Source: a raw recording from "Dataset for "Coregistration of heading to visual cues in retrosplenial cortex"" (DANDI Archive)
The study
The authors ask how retrosplenial cortex aligns the sense of heading with visual landmarks. Awake mice are head-fixed under a two-photon microscope inside a round, air-floated chamber with visual cues on its wall. Across the collection, heading changes by motor, by the mouse's paws or by turning the mouse, and local neurons or incoming axons are imaged.

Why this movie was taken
It is one of many recordings, here from female mouse SKKS089 with the second of two wall-cue sets, swapped between recordings. Excitatory neurons of posterior dysgranular retrosplenial cortex express GCaMP6s (Slc17a7-Cre; brighter when calcium rises with firing). Single fluorescence panel, 1.63 µm per pixel, about 780 µm across. A motor turns wall and floor around the mouse throughout: heading starts at 84 degrees, and full turns end at 17.2, 34.6 and 52.1 s. Cue positions are not recorded; the block is stated as lit by protocol. The 150 frames span 0-59.6 s, 0.4 s apart, each averaging four raw frames, at the paper's 10 frames/s (the file states about 20). Sideways motion was corrected; focus shifts and bleaching were not. Smoothing and averaging hide fast or faint changes. Contrast is fixed; orientation may be rotated or mirrored.

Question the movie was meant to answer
Does the activity of individual neurons vary with heading relative to the wall cues, and is any such pattern repeated from turn to turn?

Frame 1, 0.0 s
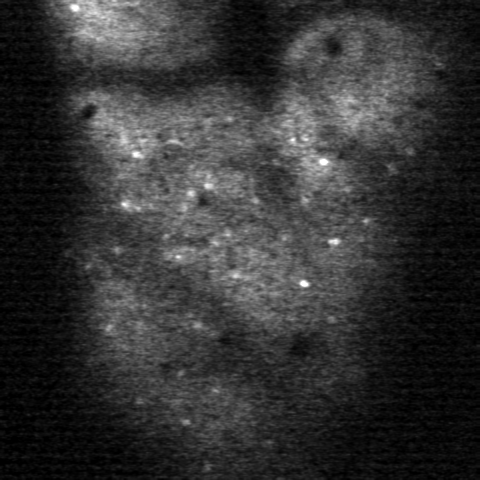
Excitatory neurons of posterior dysgranular retrosplenial cortex sit in a felt of their own dendrites and axons, all carrying GCaMP6s. This area receives visual input and head-direction signals, and other work finds cells there that fire over a limited range of headings, so it is a plausible place to anchor an internal compass to landmarks. Here the head is fixed while the chamber turns at about 21 degrees per second, so the vestibular organs sense no head rotation; vision mainly carries the heading change, though floor motion could add touch or prompt stepping. A heading-tuned neuron should brighten once per turn, at a similar angle, roughly every 17.4 s. GCaMP6s takes a second or more to decay, so each response will lag and smear across tens of degrees.

At the start, at 84 degrees, the population looks sparse: a handful of compact, roughly cell-body-sized spots stand out from diffuse neuropil, and most somata are too dim to separate from it. Those bright cells may be firing, or may simply have high resting calcium or heavy expression; one frame cannot tell. Broad dark bands and small dark holes are probably blood vessels, which lack the indicator and shade the tissue beneath.

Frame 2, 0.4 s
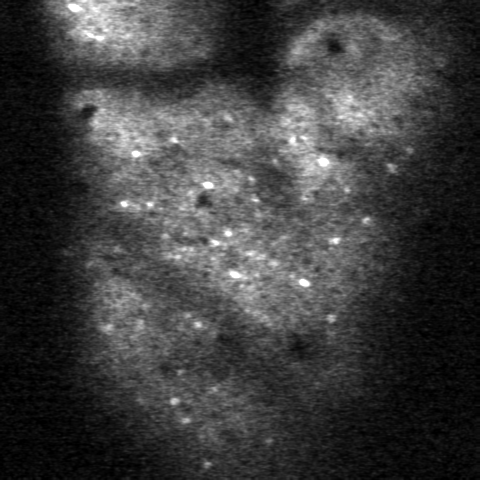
The tissue probably shifts in depth under the focal plane just as many neurons and the surrounding neuropil gain signal, so this sudden turnover cannot be read as a heading response. Somata brighten together, including one beside the central vessel and a few in the middle of the field, and neuropil rises by about a fifth. GCaMP6s rises fast enough to explain these gains. But the fine texture of the background at 0.0 s matches the following frames poorly, and a thin curved process gives way to a compact spot in the same place, as if another slice of the cell had come into view. A soma next to the central vessel loses about a third of its signal, which calcium clearance alone could do.

A small postural jolt or stepping as the turn begins could both move cortex and excite its neurons, perhaps through shared arousal, though behaviour is not visible here; the chamber has turned only about 8 degrees. Two of the brightest somata persist, making them safer cells to follow.

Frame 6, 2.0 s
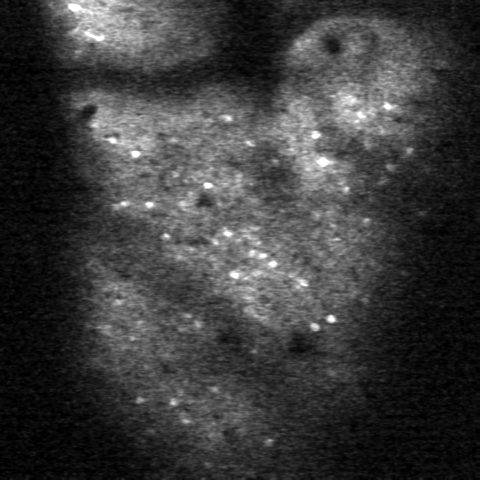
Different neurons are now prominent, mainly through calcium transients as separate cells start firing. A cluster in the middle of the field brightens over about a second, as does a pair of somata beside a lower vessel, while a soma near the brightest upper cell appears only by 2.0 s. These staggered rises suit separate bouts of firing better than one shared arousal burst.

The fades are less clear. One of the brightest mid-field somata holds until about 1.2 s, stretches, then dims. GCaMP6s decay could produce that time course, but the change in shape leaves room for a different slice of the cell coming into focus. The background texture and the lower vessel show no steady change after 0.4 s, so further depth movement is at most slight.

Several bright somata persist, so the plane has not been wholly replaced. The chamber has turned about 33 degrees since 0.4 s; only recurrence near this heading on later turns would suggest tuning.

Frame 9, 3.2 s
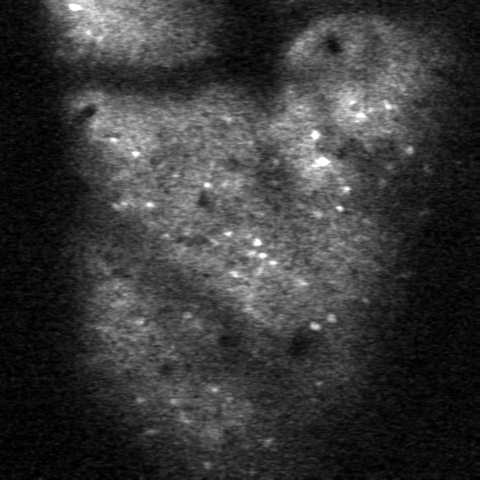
Activity in this patch is passing from some neurons to others, and calcium signalling explains these changes better than tissue movement does. Several somata of the mid-field cluster dim progressively over 1.2 s, a pace that fits GCaMP6s decay after firing slows. Meanwhile a soma about 25 µm from a still-bright member of the cluster climbs steadily, and another brightens below the brightest upper cell. Of the pair beside the lower vessel, one dims while its partner stays bright. Such divergence between neighbours argues against a shared arousal signal, and vessel outlines and background texture hold steady, although small depth shifts could still contribute. An elongated bright structure near the upper edge fades over about 0.8 s, fast but within reach of calcium clearance.

The brightest upper soma barely changes over about 25 degrees of rotation, perhaps from sustained firing or high baseline fluorescence. The two rising cells are candidates for heading tuning, but a single pass cannot separate that from spontaneous firing; recurrence about 17 s later would.

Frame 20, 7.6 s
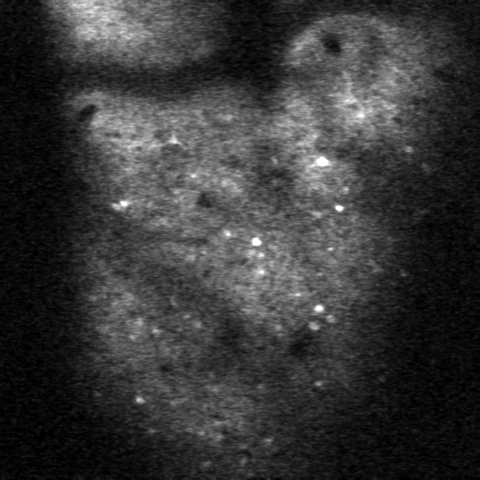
The active set keeps turning over one cell at a time, as expected if these neurons fire in separate bouts rather than as a shared state. A soma just above the lower vessel pair switches on between 4.8 and 5.6 s and stays bright to 7.6 s. Of the pair itself, one member fades while the other, about 30 µm away, stays bright. The soma above the brightest upper cell dims gradually from about 4.8 s and is nearly lost by the end, a pace that fits GCaMP6s decay after firing stops.

A triangular structure with thin extensions appears by 6.8 s, then weakens. It is probably a pyramidal neuron or branching dendrite with calcium raised in its processes, although a small depth shift could also reveal it; vessel outlines stay fairly steady.

The chamber has turned about 91 degrees since 3.2 s. The brightest upper soma and a mid-field soma remain bright throughout, which argues against narrow tuning unless high baseline masks it. The newly active soma is a cleaner candidate: heading tuning predicts its return near 22-23 s.

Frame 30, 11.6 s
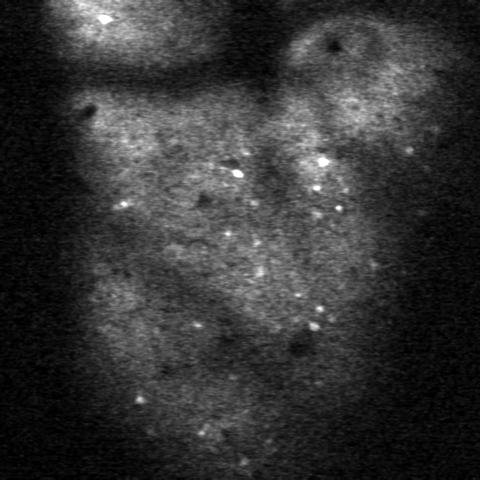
Firing appears to pass to another set of neurons as the chamber turns a further 83 degrees or so. The mid-field soma that had stayed bright dims steadily from about 8.8 s, to roughly half its brightness by 11.6 s, so its activity does change, and broad heading tuning is possible after all. A soma just above the brightest upper cell rises by 9.6 s and is gone by 11.6 s, a course that fits one brief bout followed by GCaMP6s decay. Another, just below it, strengthens overall. The candidate above the lower vessel pair weakens, while the faded member of the pair recovers for about 2 s.

The most striking newcomer switches on between 9.6 and 10.4 s, with a thin process alongside. A dark hollow, probably a vessel, becomes clearer beside it, but the background texture gives no sign of a depth shift, so firing is the likelier cause. Near the upper edge a compact soma also climbs from about 10 s, roughly 30 µm from the elongated structure that faded earlier and so probably a different cell. If the newcomer is heading-tuned, it should return near 27-28 s.

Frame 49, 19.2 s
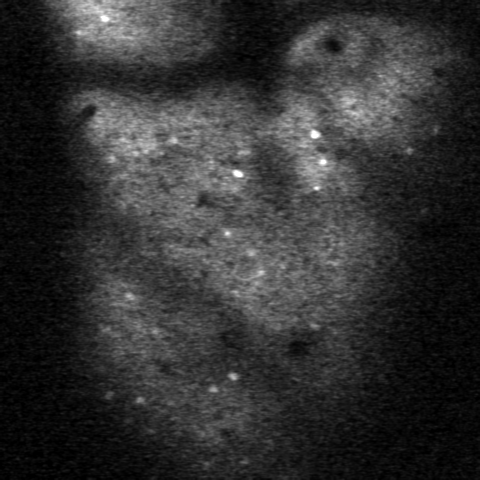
The chamber has completed one turn, allowing a first comparison at matched heading: 19.2 s corresponds to about 2.0 s. The population only partly returns. The pair beside the lower vessel, prominent then, is now faint after fading gradually, which weakens the case for reliable heading tuning there. A soma just above the brightest upper cell switches on between 15.2 and 16.8 s and stays bright. It is probably the one active near 2 s, but its bout near 9.6 s argues against a single preferred heading.

Bouts continue one cell at a time: two neighbouring somata light up around 12.8-14.0 s and fade, then a mid-field soma peaks near 16.8 s and decays at a GCaMP6s-like pace. The brightest upper cell begins to dim near the end, so its signal was not just fixed baseline. The newcomer of 10.4 s persists through more than 180 degrees, ruling against narrow tuning.

The triangular pyramidal-like cell and its long side branch brighten again for about 2 s around 15.2 s, roughly half a turn from their 6.8 s heading, which also speaks against one preferred direction. A curved process about 40 µm across shows at 19.2 s; it could be a neurite filling with calcium or a passing change of focus.

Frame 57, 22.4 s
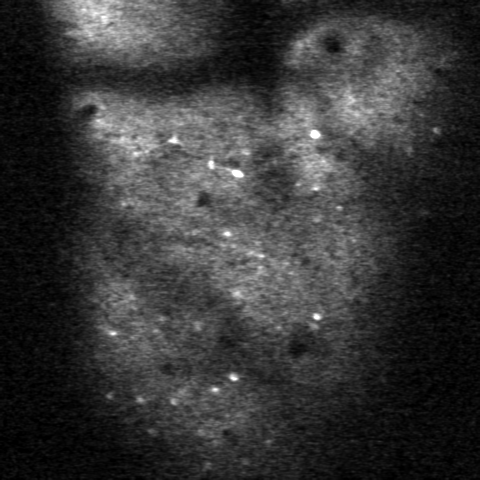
The leading candidate for heading tuning fails its first test. The soma that came on just above the lower vessel pair near 5 s was due back near 22.6 s, but it stays dim. The soma that lights up there between 21.2 and 22.0 s sits about 14 µm away and was dark through the first turn, so it is a different neuron starting a bout of its own.

The triangular pyramidal-like cell with short processes climbs from 19.6 to 22.0 s, then eases. That slow rise suits accumulating calcium, but it now has bouts at several headings, counting those near 6.8 and 15.2 s.

Other cells do not repeat. The brightest upper soma, active at this heading last turn, fades away over about 3 s, while the soma above it stays bright. The newcomer of 10.4 s brightens again, and a thin process now joins it to a small bright body: a neurite filling with calcium, or a slice shifting into focus. The curved process vanishes within 0.4 s; its brevity suggests focal movement or a brief local transient.

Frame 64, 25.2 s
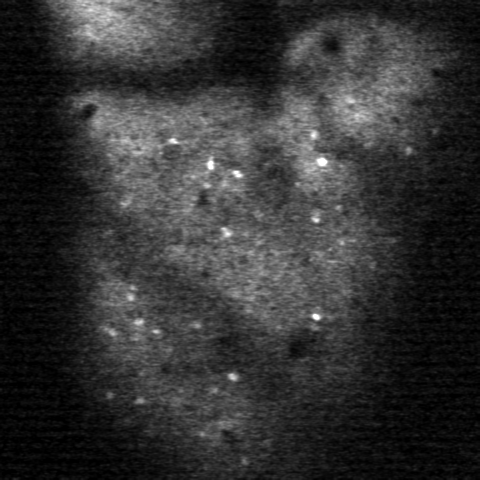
A brief event raises calcium across several neurons at once, unlike the earlier one-cell-at-a-time bouts. Between 23.2 and 24.0 s, three or more somata beside the lower diagonal vessel light up together, along with a spot near the small mid-field hollow. The spot fades over about a second, at a GCaMP6s-like pace. Neuropil brightens by about 4% at the same time while vessels and background texture stay as they were, so shared input or arousal is a better explanation than a shift in depth.

Other neurons change separately. The soma above the brightest upper cell dims while that brightest cell, about 50 µm away, recovers from 22.8 s. The newcomer of 10.4 s fades from about 25 s while its linked partner, which strengthened at 24.4 s, stays bright, making a single filling neurite less likely.

The triangular cell stays bright until 24.8 s, covering the heading of its 6.8 s appearance, but its earlier bouts elsewhere allow at most broad tuning. The soma that came on near 21-22 s beside the lower pair stays bright, while the first-turn candidate next to it remains dark.

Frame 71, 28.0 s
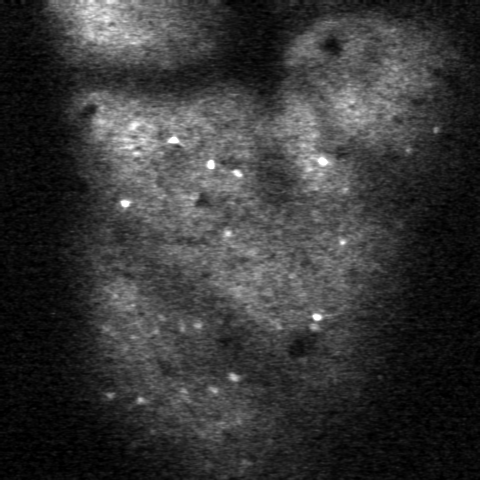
The brief shared event beside the lower diagonal vessel is ending, and activity returns to separate bouts as the chamber turns about 58 degrees. The somata that lit together near 24 s fade over roughly 1-2 s while vessel outlines stay fairly steady. That supports a calcium transient with GCaMP6s decay, although a small depth shift remains possible.

Other neurons follow their own course. A soma on the opposite side of that vessel switches on between 25.6 and 26.0 s and stays bright; another, across the field, appears by 26.4 s as a neighbour fades. If the first is heading-tuned, it should return near 43 s, although it was also bright through most of the first 13 s.

The 10.4 s newcomer, nearly faded by 27.2 s, recovers by 28.0 s. It lies in the same place and returns within about 10 degrees of its first onset, as heading tuning predicted; its long first bout, and a rise in the triangular pyramidal-like cell between 27.2 and 27.6 s with brighter neuropil nearby, leave shared input or coincidence open.

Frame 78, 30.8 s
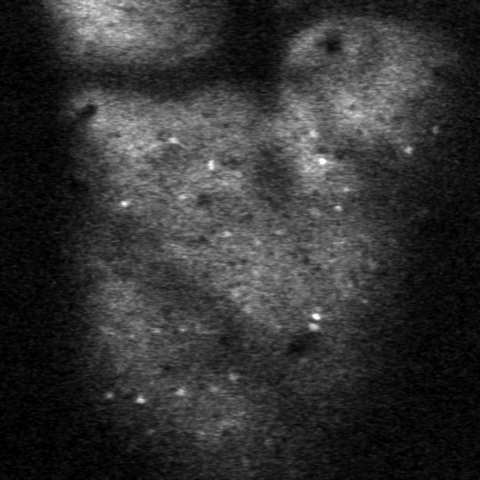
Several mid-field neurons lose calcium over these 2.8 s, probably because their bouts of firing have ended. The triangular pyramidal-like cell dims after about 29.6 s to roughly 60% of its peak by 30.8 s. Of two neighbouring mid-field somata, the 10.4 s newcomer falls to less than half between 28.8 and 30.0 s, while its former partner fades more slowly. Both losses fit GCaMP6s decay, and vessel outlines and background texture stay fairly steady.

A general focal loss would not easily explain the cells going the other way. The brightest upper soma, about 140 µm from the newcomer across the central dark vessel, keeps shining. The soma just above it switches on by 29.6 s, then eases; this cell already had bouts starting near 2, 9 and 16 s, so it fires at scattered headings. Near the dark hollow beside the lower vessel, the persistent member of the original pair strengthens under the bright soma that came on near 21-22 s.

The chamber has turned about 58 degrees. If heading drives the latest onset above the upper soma, it should recur near 46-47 s.

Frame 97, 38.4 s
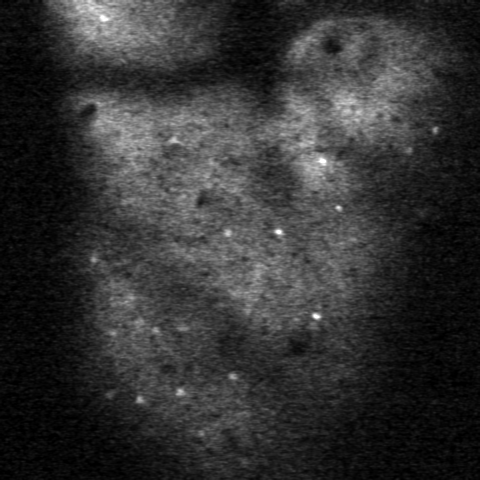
Around the end of the second turn, several scattered neurons raise calcium almost together, on top of the one-cell-at-a-time bouts. By 34.4 s, somata near the mid-field hollow, toward the central vessel and beside the lower diagonal vessel are all bright. Most weaken by 36.0-37.2 s, as GCaMP6s decay would allow, and vessel outlines and background texture stay fairly steady. The one toward the central vessel is the newcomer of 10.4 and 28.0 s, now firing about 130 degrees after its last onset.

This heading nearly matches the joint brightening at 0.4 s. However, a similar event came near 24 s, roughly 215 degrees away, so shared input or a change in arousal is probably a better explanation than heading tuning.

One mid-field soma behaves differently: it switches on by 33.2 s, before the shared event, and outlasts it, staying bright through about 110 degrees. It lies some 75 µm from the soma that peaked near 16.8 s, so this is a first bout; tuning predicts another onset near 50-51 s. A second mid-field soma, about 80 µm away, flares at 34.4 s, nearly disappears by 37.2 s and is back by 38.4 s, which suggests irregular firing.

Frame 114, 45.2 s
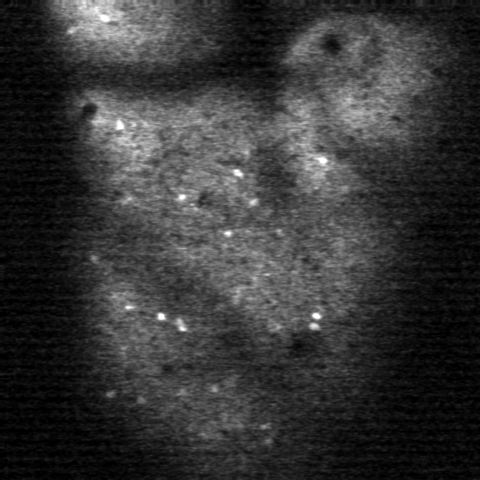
Several neurons appear to fire together twice within about 2.5 s, with calcium clearing in between. Somata beside the mid-field hollow and toward the central vessel, and a mid-field soma, are bright at 42.8 s, sink to a third or so of that by about 44 s, and jump back together at 45.2 s. The fall is progressive and fits GCaMP6s, whose half-decay in transgenic cortex averaged about 0.4-0.65 s (PMC4177405). Neuropil brightens slightly at 45.2 s and its fine texture does not change, so shared input or arousal is likelier than movement, though a small depth shift cannot be excluded.

The soma toward the central vessel is the 10.4 s newcomer. Its onsets at 10, 28.0 and 45.2 s fall within about 10 degrees of each other, the best repeat so far, but it also came on at 34 and 42.8 s.

Other cells change against this pattern. The mid-field soma active since 33.2 s fades mostly after 43.6 s, a bout of more than 200 degrees. A soma beside the diagonal vessel, lit by 42.8 s, stays bright, while a triangular soma near the upper vessels climbs. It lies about 90 µm from the pyramidal-like cell of 27.4 s, now dark, so it is another neuron. The soma due near 43 s does not return, and the first-turn candidate above the lower pair misses its 39-40 s return while its neighbour stays lit.

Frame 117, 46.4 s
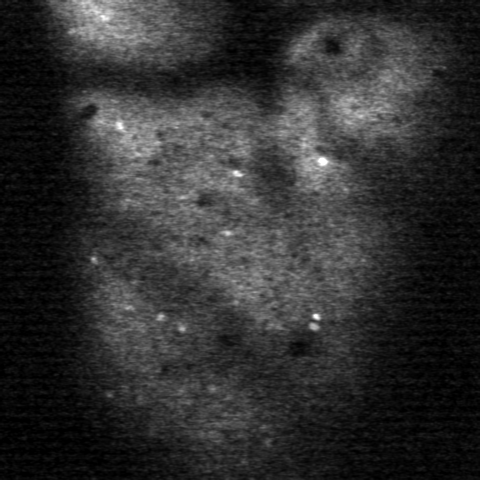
Calcium clearance after the shared firing at 45.2 s explains most of this joint dimming. Somata beside the mid-field hollow, lower down beside the central vessel and along the lower diagonal vessel, all bright at 45.2 s, weaken together. Most fall to between a third and two thirds over 1.2 s; the one beside the central vessel loses about 40% in its first 0.4 s, still within reach of GCaMP6s decay. Neuropil dims by about a tenth over the same time, as expected if a shared input is ending, and vessel profiles and background texture do not change detectably.

The loss is not uniform. The soma across the central vessel strengthens, the 10.4 s newcomer and the two bright cells above the lower vessel lose only a little, and the triangular soma near the upper vessels barely dims, so these cells probably keep firing. That triangular soma is not the one that dimmed after 28.8 s, so the two cannot be compared for tuning. The soma expected near 46-47 s shows no clear onset yet.

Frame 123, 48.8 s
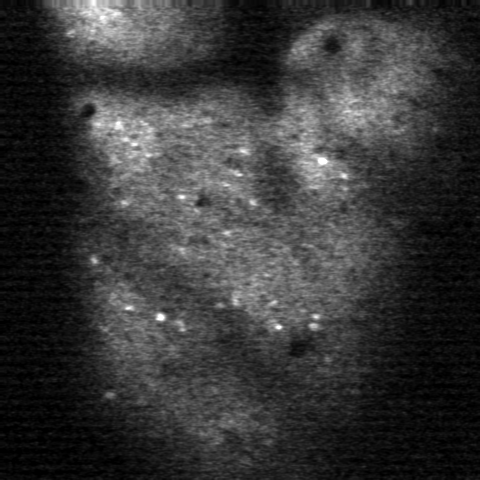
The brain jolts at about 48.4 s, and a burst of calcium across many neurons follows. Background texture is disturbed only at 48.4 s, and a filled strip left by motion correction along the upper edge at 48.8 s confirms a sideways shift. By 48.8 s the texture is restored, yet neuropil has brightened by about 12% and many cells around the mid-field hollow, beside the central vessel and near the upper dark vessel appear almost at once, while the two cells above the lower vessel return. Movement probably came with shared firing; in visual cortex, fidgets are broadcast across areas (PMC9512619). Some of the smallest spots may still be focal.

Before this, the signal changes cell by cell. Two somata beside the lower diagonal vessel brighten from 46.8 to 47.6 s and stay bright, while the mid-field somata fade over 0.8-1.2 s. That opposite course suits separate firing. Another soma near the lower pair rises from about 47.6 s, just before the jolt.

The chamber turns about 50 degrees while the soma across the central vessel stays bright. The cell above it, expected near 46-47 s, shows no clear return, which weakens its case for heading tuning.

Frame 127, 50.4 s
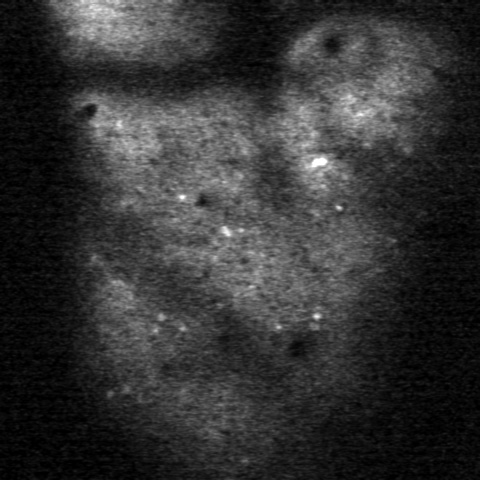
The burst that came with the jolt is dissolving, mainly because calcium clears from cells and neuropil that had been active together. Neuropil falls back over about 1.2 s. The 10.4 s newcomer beside the central vessel brightens at 49.2 s and halves by 50.0 s, and a soma beside the lower diagonal vessel dims steadily, both at a GCaMP6s-like pace. A few small spots near the upper dark vessel vanish within 0.4 s as the strip left by motion correction disappears, so those may have been focal.

Other neurons hold or gain signal. The soma beside the mid-field hollow stays bright, as does one of the lower pair while its partner weakens. A mid-field soma brightens by 49.2 s and stays on, but it lies about 80 µm from the cell active from 33.2 s, which remains dark, so it gives no support for that cell's predicted return. Across the central vessel, the bright soma broadens by 50.0 s as a close neighbour becomes active or enters focus.

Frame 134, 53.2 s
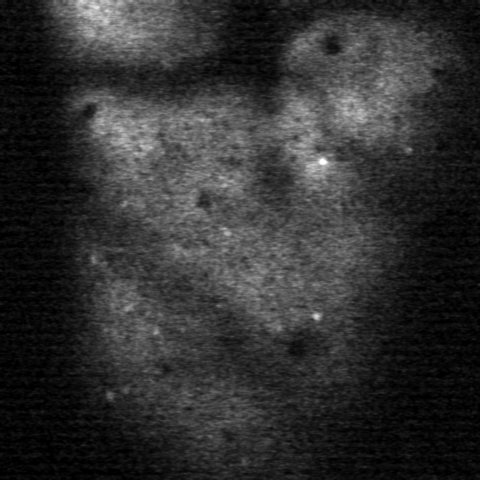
Most of the neurons lit around the jolt are falling quiet, probably because their firing has stopped and GCaMP6s is releasing calcium. The soma beside the mid-field hollow fades progressively and is gone by 52.0 s, while the mid-field soma holds until about 50.8 s, then drops to roughly half by 52.0 s. Vessel outlines stay fairly steady, one of the lower pair stays bright, and a soma beside the lower diagonal vessel brightens until 51.2 s before fading, so a uniform focal loss is unlikely.

Across the central vessel, the broadened signal shrinks to one compact soma, which supports the earlier idea that a neighbour had briefly become active or entered focus.

The third turn ends at 52.1 s without the joint brightening seen near 0.4 and 34.4 s, further weakening heading as its cause. The mid-field soma that stayed lit from 33 to 44 s does not return near 50-51 s. The three mid-field somata bright near 16.8, 33.2 and 50 s are separate cells, 75-85 µm apart, so together they do not make one neuron repeating each turn.

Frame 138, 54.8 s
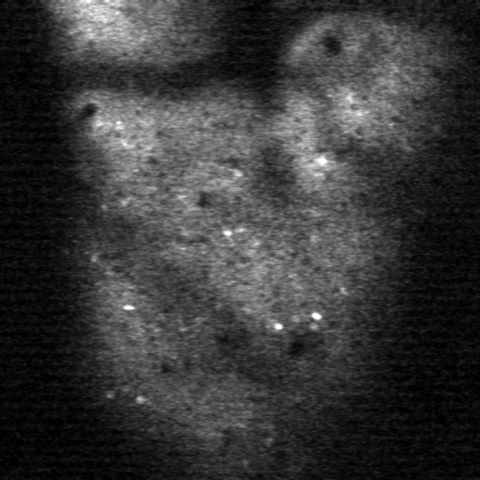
A few neurons fire in their own bouts, then a broader burst of calcium joins them. A soma beside the lower diagonal vessel and another about 60 µm from the lower pair climb from 54.0 s through 54.8 s while most mid-field cells stay dim, a staged rise that fits calcium accumulating during firing.

At 54.8 s, mid-field somata, others near the upper dark vessel and one at the lower edge of the tissue brighten nearly together. Neuropil brightens over two steps, by about 14% in all, while vessel profiles and background texture keep their pattern, so shared input or arousal is likelier than a shift in depth, though a small one could contribute. One mid-field soma dips near 53.6 s, then climbs from 54.4 s. Across the central vessel, the bright soma persists.

The cells above the lower vessel show no repeat at this heading. The brighter one has been lit for most of the time since 22 s but was dark here on the first turn; its partner, one of the original pair, was bright here on the first turn, and now gains only modestly at 54.8 s.

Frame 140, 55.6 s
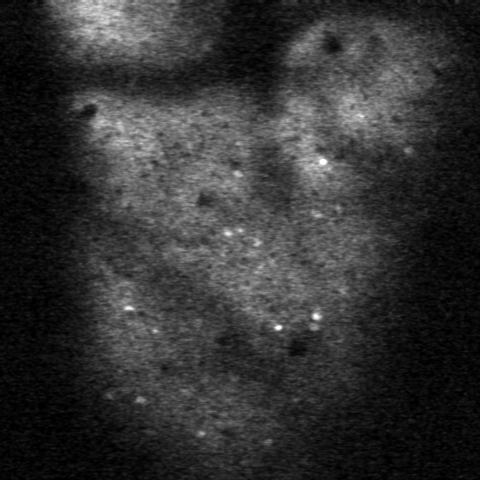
The burst at 54.8 s breaks up unevenly as calcium clears from some neurons while others keep firing. Somata near the upper dark vessel lose about 40% of their contrast within 0.4 s, fast but within reach of GCaMP6s decay, and neuropil falls back over 0.8 s. Vessel profiles and background texture hold, so any depth shift is small.

The mid-field trio diverges: its brightest soma drops by 55.2 s and then holds, its close neighbour stays lit, and a third strengthens into a hook-like outline by 55.6 s. That outline could be calcium in the cytoplasm around a darker nucleus, or a new slice of the cell. The soma beside the lower diagonal vessel stays bright, and a faint spot well below the bright soma across the central vessel strengthens at 55.2 s and persists.

Of the cells above the lower vessel, the long-lasting bright one and the soma about 60 µm from it stay bright, while the dimmer pair member fades. With only about 17 degrees turned, none of this adds evidence for heading tuning.

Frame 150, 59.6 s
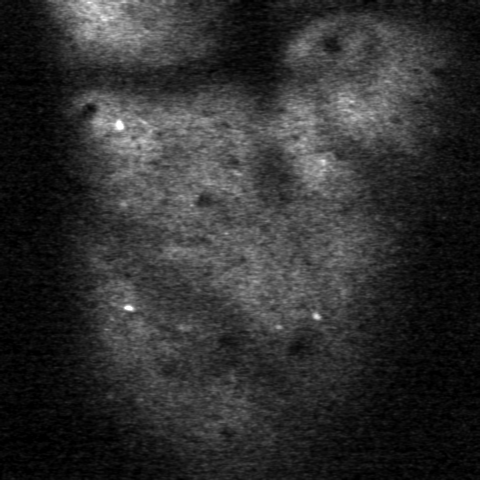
Activity passes to a soma beside the small upper dark vessel while most neurons lit since 54.8 s fall quiet. It appears by 56.8 s, climbs by 57.6 s and stays bright, probably through sustained firing. Meanwhile the mid-field trio fades by about 57 s, the lower-edge somata weaken, and the soma about 60 µm from the lower pair and the one across the central vessel dim over two or more seconds, the latter to a little over half. These losses suit GCaMP6s decay, and vessel outlines hold steady, so depth movement explains little here. The soma beside the lower diagonal vessel dips, then brightens from 57.2 s.

The newly lit soma is the triangular one that was bright from about 44 to 50 s; it was dark at this heading on all three earlier passes. The pyramidal-like cell of the first two turns, about 90 µm away, remains dark. The first-turn candidate above the lower pair misses its third return near 57 s, while its neighbour is still bright after some 37 s with only brief dips, more than two full turns. Cells here clearly vary in activity, but none I followed repeats reliably; three and a half turns cannot exclude weak or broad heading tuning.

